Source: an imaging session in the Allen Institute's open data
# Starting, braking and glancing: somatostatin cells in four visual areas of a running mouse

Five inhibitory neurons lay in one small patch of the anteromedial visual area (AM) while a mouse watched flashing pictures. One became active as the mouse broke into a run. A second joined about a second later and stayed on until the run ended. A third, less reliably, flared as the mouse braked. A fourth burst after most jumps of the eye in one particular direction. Only the fifth was mainly concerned with the screen, and it answered one picture out of eight.

All five carried the same genetic label, that of somatostatin (Sst) cells, which are often treated as a single pool of inhibition. Their counterparts in three other visual areas were more visual but just as individual. Over all four areas, more than a quarter of the cells were switched off by pictures and on by the blanks between them. This is one session in one mouse, with 28 usable cells, all active enough to be detected. It shows what single Sst cells can do much better than it shows how common each kind is.

## The circuit and the experiment

From other work, Sst cells mostly inhibit the dendrites of pyramidal neurons, where inputs are combined. They are excited by nearby pyramidal cells through synapses that strengthen during a burst (Pala and Petersen, 2015). They inhibit, and are inhibited by, a second class of interneuron, the VIP cells. In primary visual cortex (V1), Sst cells tend to prefer high contrast and VIP cells low contrast (Millman et al., 2020). The simple expectation is that Sst cells come on with a picture and rest when the screen is blank.

The mouse, a seven-month-old male, had been trained to lick when a picture changed. On this day the spout was withdrawn and it only watched, free to run on a wheel. The eight natural pictures were not its training set, though it had met them before. Each flash lasted 0.25 s and was followed by 0.5 s of grey. A picture repeated about twelve times before another replaced it. The hour held 353 changes and 171 omitted flashes, with five minutes of grey screen before and after, and five minutes of film closed the session. The mouse ran for about 60% of the hour, typically at 38 cm/s and in bouts of about 7 s. This stop-and-go habit makes the phases of a run separable.

Two-photon calcium imaging followed 14 cells in V1 (seven at 125 µm deep, seven at 260 µm), six in the lateromedial area (LM, 240 µm), three in the anterolateral area (AL, 270 µm) and five in AM (205 µm). The shallow V1 field became unstable, so its cells contribute only the first 20 minutes of pictures. Activity is given as ΔF/F, the rise in a cell's fluorescence above the surrounding glow, as a percentage of its resting brightness with background included. Faint light from the screen, visible in every field, confirmed the stimulus timing to about 20 ms.

## Three AM cells divide a run between them

Movement mattered more than pictures in four of the five AM cells (only narrowly in the braking cell), but in just four of the other 23. In the median AM cell, running and eye movements predicted 33% of the variance in held-out activity, and pictures predicted 4%. Elsewhere the order was reversed: 3% for movement and 13% for pictures.

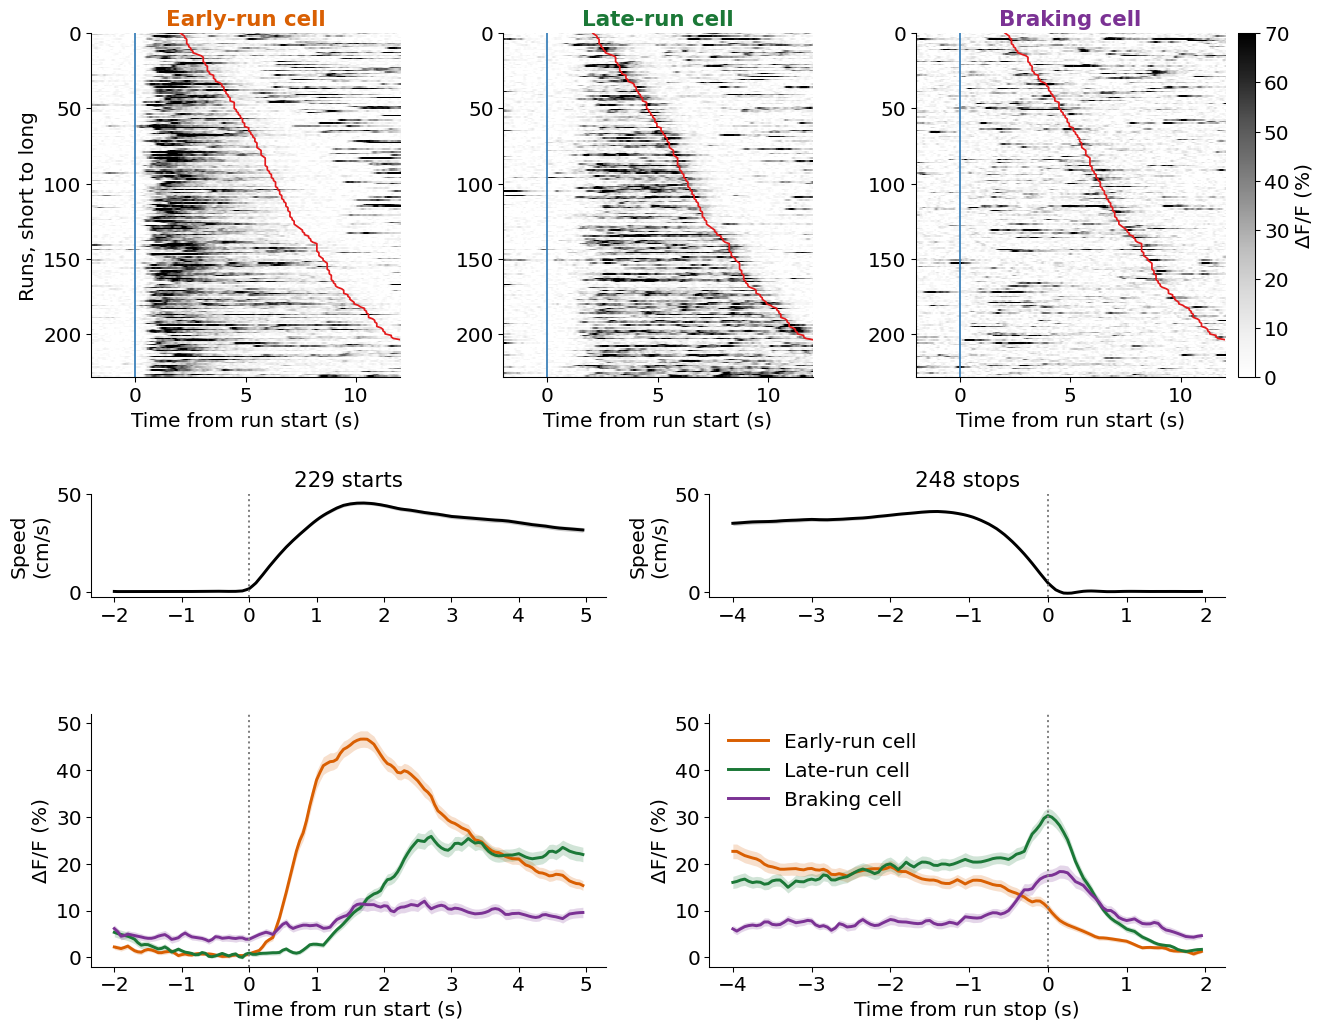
In the upper panels each row is one run, starting at the blue line and ending at the red. The lower panels show averages around starts and stops.

The early-run cell was almost silent at rest and responded on 85% of 229 starts. It reached half its peak in 0.7 s, peaked at 47% ΔF/F after 1.7 s, and then faded while the mouse ran on. The late-run cell, roughly 75 µm away, needed 1.8 s to reach half its peak. It then stayed active however long the run lasted.

Neither was a simple speedometer. In long runs the mouse moved at 42 cm/s both just after the first second and during the sixth. Between those moments the early-run cell fell from 42% to 18% ΔF/F, while the late-run cell rose from 5% to 23%. Time since the start mattered more than acceleration. Once a run was three seconds old, each cell's activity differed by only 20 to 30% between speeding up and slowing down.

The braking cell was less dependable. On average it climbed from 8% to 18% ΔF/F as the mouse halted, peaking within 0.2 s of the stop. But it gave a clear response on only a quarter of 248 stops, and two-thirds of its bursts came at other times. The late-run cell added a similar peak at the halt, from 20% to 30%.

The early-then-late order did not need pictures. On the plain grey screen the two cells reached half their peaks at 0.9 and 2.0 s. It also held in both halves of the hour and in runs that began without an eye movement. Pupil size, an index of arousal, together with sideways brain motion predicted less than running did and added almost nothing to it. The AM cells were fairly stable, losing 15 to 30% of their brightness above background over the hour. The stopping signal is less secure: on the grey screen it was marginal in the braking cell, and the late-run cell lost its extra peak.

The source is a guess. A single arousal signal would not easily give neighbours such different time courses. AM adjoins parietal cortex, where one Sst subtype is known to fire as mice correct their course (Green et al., 2023). These cells may each listen to a different group of pyramidal neurons that carries movement information. Whatever drives them, dendritic inhibition in this patch probably changes hands over the course of a run. Such signals were not unique to AM, since one shallow V1 cell also rose slowly after starts and stayed on.

## A fourth AM cell reports eye movements in one direction

The mouse made hundreds of saccades, quick and mostly horizontal jumps of the eye. Those in one direction, called A here, came mostly at rest. Those in the opposite direction, B, came mostly during running.

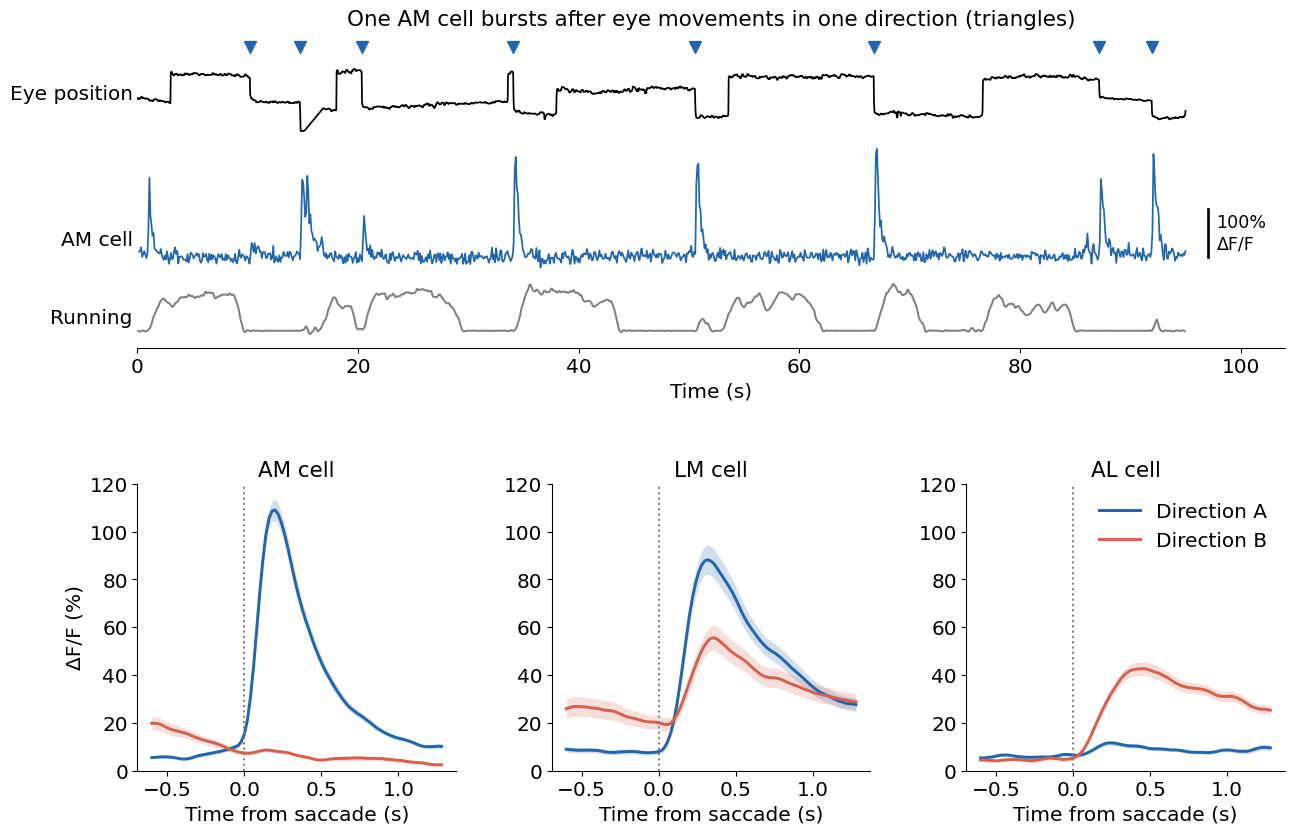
One AM cell responded to 81% of 308 saccades in direction A and to 2% of 233 in direction B. A response here means a rise of more than 20% ΔF/F, which happened at 4% of random moments. The signal began to climb within about 60 ms of the saccade and peaked near 0.2 s, at more than 100% ΔF/F. Of the cell's 289 large bursts, 77% followed such a saccade. Pictures predicted essentially none of its variance.

At first sight this cell seemed to mark the start of running. But its average response was 71% ΔF/F at starts that included a direction A saccade, and zero at the 170 starts that did not. Its preference also held when the mouse was still: it answered 90% of 238 A saccades and 2 of 16 B saccades. Fast running weakened it, so that above 15 cm/s it answered only 22% of 36 A saccades. It was also weaker during the closing film, answering about a third of 22 mostly smaller ones. A jolt of the brain is an unlikely cause, because the braking cell, some 30 µm away, showed no burst.

Two cells elsewhere had strong saccade responses. An LM cell rose by 60% ΔF/F after A saccades and 19% after B. An AL cell preferred the reverse, with 26% after B and about 5% after A, although running may contribute to that difference. All three responded on the blank screen, where the AM cell answered 30 of 33 A saccades.

Mouse V1 is known to receive a non-visual, direction-specific saccade signal from the pulvinar nucleus of the thalamus (Miura and Scanziani, 2022). A similar input could drive these cells and briefly inhibit dendrites just after the gaze shifts. The recording does not prove a non-visual origin. The screen's edges still sweep across the retina, the AM cell did not clearly lead the eye, and an accompanying attempt to turn the head would have gone unmeasured.

## Eight cells are active in the gaps between pictures

Twenty-six of the 28 cells clearly followed the rhythm of the flashes, in three different ways.

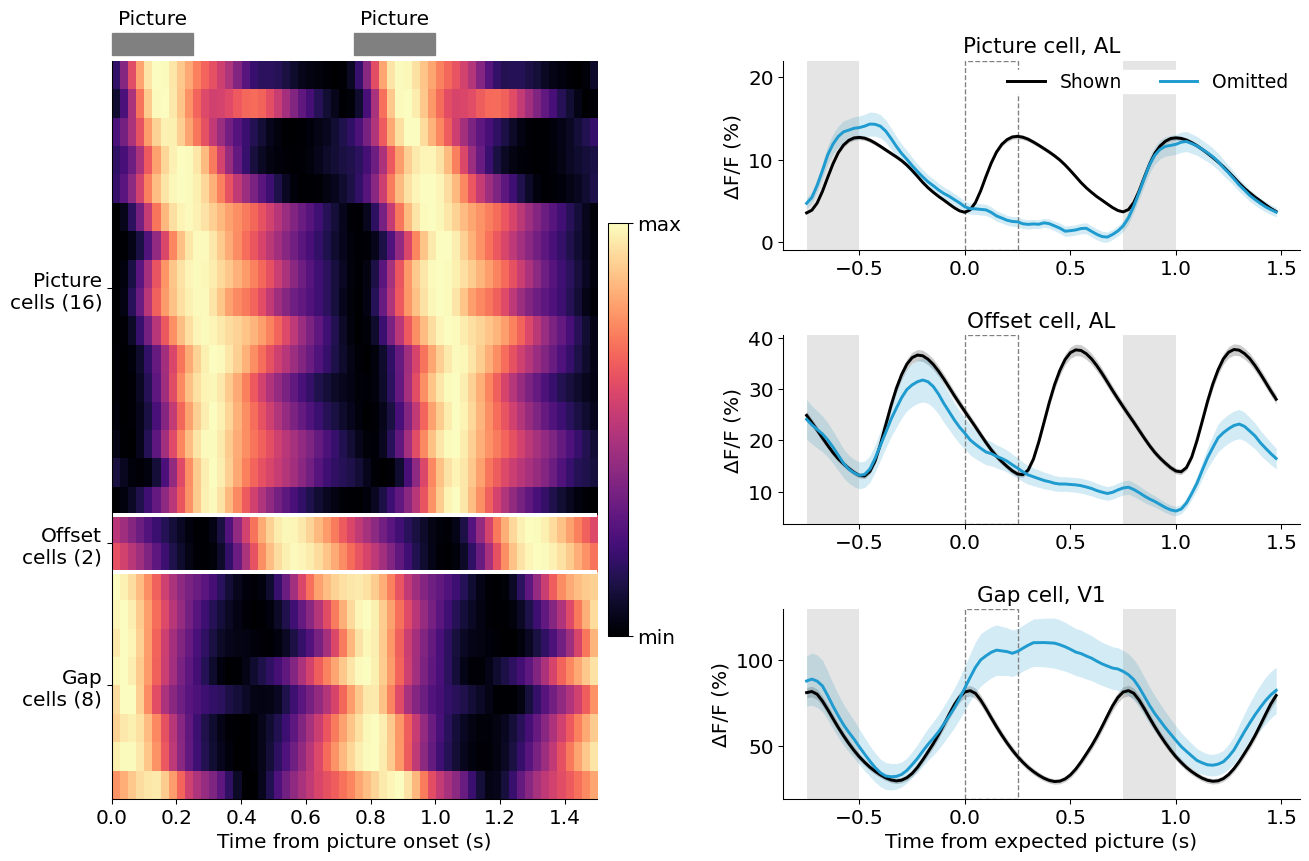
On the left, each row is one cell's average over two flashes, scaled to its own range. Sixteen picture cells rose during the flash and peaked about 0.1 to 0.3 s after its onset. Two offset cells, one in LM and one in AL, rose when the picture vanished and peaked 0.3 s later. Eight gap cells climbed through the late part of the grey interval and fell once the next picture arrived. In seven of them, firing inferred from the calcium signal dropped by about 90% or more during the picture.

Five gap cells were in V1, at both depths. The other three were the running cells of AM, so their movement signal was chopped by every flash. Gap cells kept their timing in both halves of their recordings and whether or not the surrounding glow was removed. Six kept a clear rhythm at rest, when the early-run and late-run cells were nearly silent.

Omitted flashes, shown on the right, separate the three kinds. No picture cell or offset cell clearly gained activity when a flash failed to come. Five of the eight gap cells stayed up, at 1.5 to 2.6 times their usual level for that moment. Four still did so when running speed was steady and the eye was still. That check matters, because the mouse slowed by about 5 cm/s after omissions, although it did not slow after picture changes.

This resembles the ramping of VIP cells between familiar pictures and during omissions (Garrett et al., 2020), and it is surprising in their supposed opponents. It need not mean that the cells predict the next flash. They levelled off within about 0.3 s of the missing flash and gave no separate burst. All eight were also active when the mouse ran during the opening grey screen, with no rhythm to predict. The simplest reading is that pictures inhibit these cells, perhaps through picture-driven interneurons, and grey releases them. Some may also rebound: during running, the strongest V1 gap cell reached 117% ΔF/F in omissions, against 43% on the opening grey screen. Only about half of the eight exceeded their grey-screen level, however.

## Many cells answer only one or two pictures

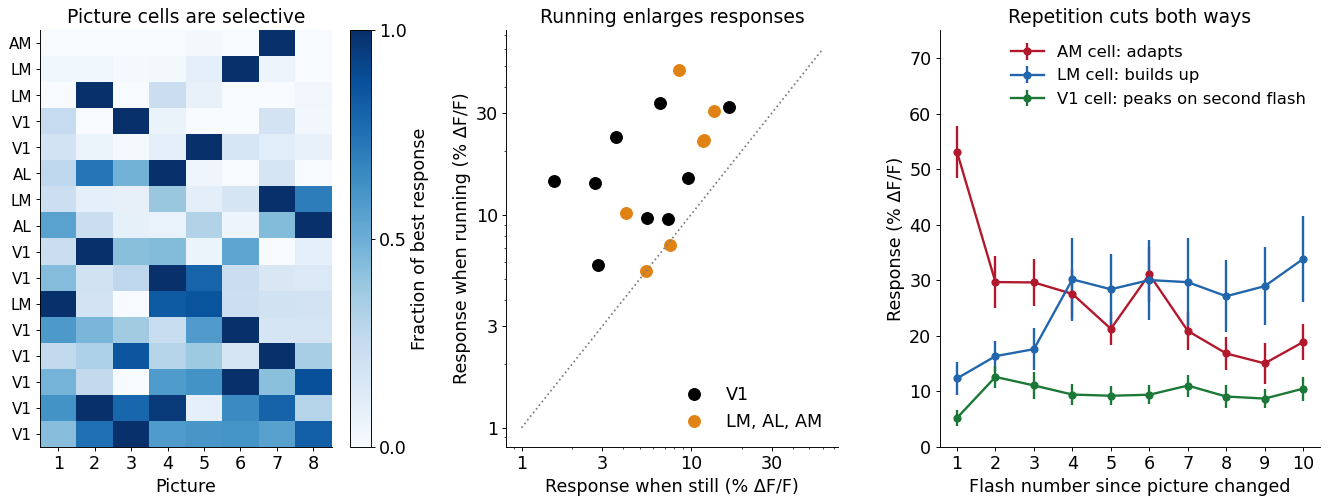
A cell that pooled all its pyramidal neighbours should answer most natural pictures. Few did, as the left panel shows. Fifteen of the 16 picture cells distinguished the pictures better than chance, even allowing for running. The median cell gave at least half its best response to only two of the eight, and five cells did so to just one. On held-out trials, the other seven pictures evoked a median of 25% of the response to the favourite. Every picture was the favourite of some cell.

Where the mouse looked also mattered. In about half of the picture cells, the response to the favourite during running changed with eye position, in two of them more than fivefold.

Selectivity extended into the blank. In all eight gap cells, the size of the climb depended on which picture had just been shown. The extreme case was a shallow V1 cell that, during running, rose by an average of 99% ΔF/F after one picture and by 1% after the others. Gaze gated this response almost completely. It averaged about 130% over 91 flashes with the eye turned in direction B, and 2% over 36 with the eye turned the other way. The cell hardly responded at rest, but the resting mouse saw that picture only four times with the effective gaze, so running itself may not be required. Nor was the picture essential, for the cell also gave large bursts on the opening grey screen.

Such tuning would follow if a few similarly tuned pyramidal cells dominated each Sst cell's input. A shift of gaze would then bring a different part of the picture into their receptive fields. Selective gap activity could be a delayed response to the removal of a particular local pattern. One caution is that the calcium indicator favours bursts, which makes tuning look sharper than it would in spikes.

## Running doubles the response to pictures

Thirteen of the 16 picture cells responded significantly more to their effective pictures during running, and none responded significantly less (middle panel). The median increase was twofold and the largest was ninefold. Twelve cells kept the effect after allowing for gaze position, and twelve after allowing for pupil size.

This goes against the simple scheme in which running excites VIP cells and thereby silences Sst cells. It agrees with earlier V1 studies, which found that running raises Sst activity when there is something to see (Pakan et al., 2016; Dipoppa et al., 2018). Here the same held for cells in LM, AL and AM. The probable cause is that running strengthens pyramidal responses, and the extra excitation outweighs any extra inhibition from VIP cells.

## Repetition weakens some cells and strengthens others

A change of picture produced no common alarm signal. Of the 18 picture and offset cells, four responded clearly more to the first flash of a new picture than to the fifth through tenth, and two responded clearly less. Calcium left over from earlier flashes can hide build-up; depending on the allowance made for it, three to five cells weakened and two to six strengthened.

The right panel shows the range. The one picture cell in AM fell from about 53% ΔF/F on the first flash to 21% on the later ones. An LM cell grew from 13% to 30%. A deep V1 cell gave 5% to the first flash and 13% to the second, and three other cells also responded clearly more to the second flash than to the first. Average running speed hardly varied along a sequence, and the contrasts between first and later flashes survived allowance for running and gaze.

Both weakening and strengthening forms of adaptation have been described in V1 interneurons (Heintz et al., 2022). The build-up here took seconds, which is probably too slow for the burst facilitation of single synapses. A gradual release from other inhibition is a plausible alternative. Either way, some Sst cells are most active when a picture is new, and others once it has persisted.

## Neighbours are barely more alike than distant cells

Once the effects of pictures and behaviour were removed, the median correlation between two cells in the same field was 0.01, across 70 pairs. It was near zero between areas and between the two V1 depths, although correlations above 0.1 were commoner within a field than between areas (about 15% of pairs against 5%). Within a field correlation did not fall with distance, over roughly 25 to 400 µm (rank correlation 0.05). Picture preferences were likewise unrelated to distance. Noise in these dim cells lowers all correlations, so weak coupling could have been missed.

A few pairs stood out. The strongest, at 0.41, was within shallow V1. The next, at 0.37, linked the highly selective V1 gap cell to the LM cell that built up with repetition. These two preferred the same picture, one responding during it and the other after it, and both responded most when the mouse ran with its eye turned in direction B. Allowing for that combination cut their correlation to about 0.2, and during the other pictures it was only 0.04. Much of their apparent coupling therefore came from liking the same view, and it need not imply a connection.

## What this adds up to

In this mouse, some Sst cell was active at every stage of the flash cycle and every stage of a run, but the active cells kept changing. Averaging them would hide most of this structure.

Molecular subtypes of cortical interneuron are known to differ in how they follow behavioural state (Bugeon et al., 2022), and the kinds seen here might be such subtypes. Their identities were not checked. This mouse line also labels a minority of fast-spiking interneurons, about 3% in the upper layers of V1 and 6 to 10% in most other areas and layers examined (Hu et al., 2013), so any one unusual cell could belong to another class. Slow drift changed the brightness of many cells outside AM, which rules out conclusions about habituation over the hour. The contrast between AM and the other areas rests on five cells in one field. It suggests, without establishing, that dendritic inhibition in AM is organised as much by the animal's own movements as by what it sees.

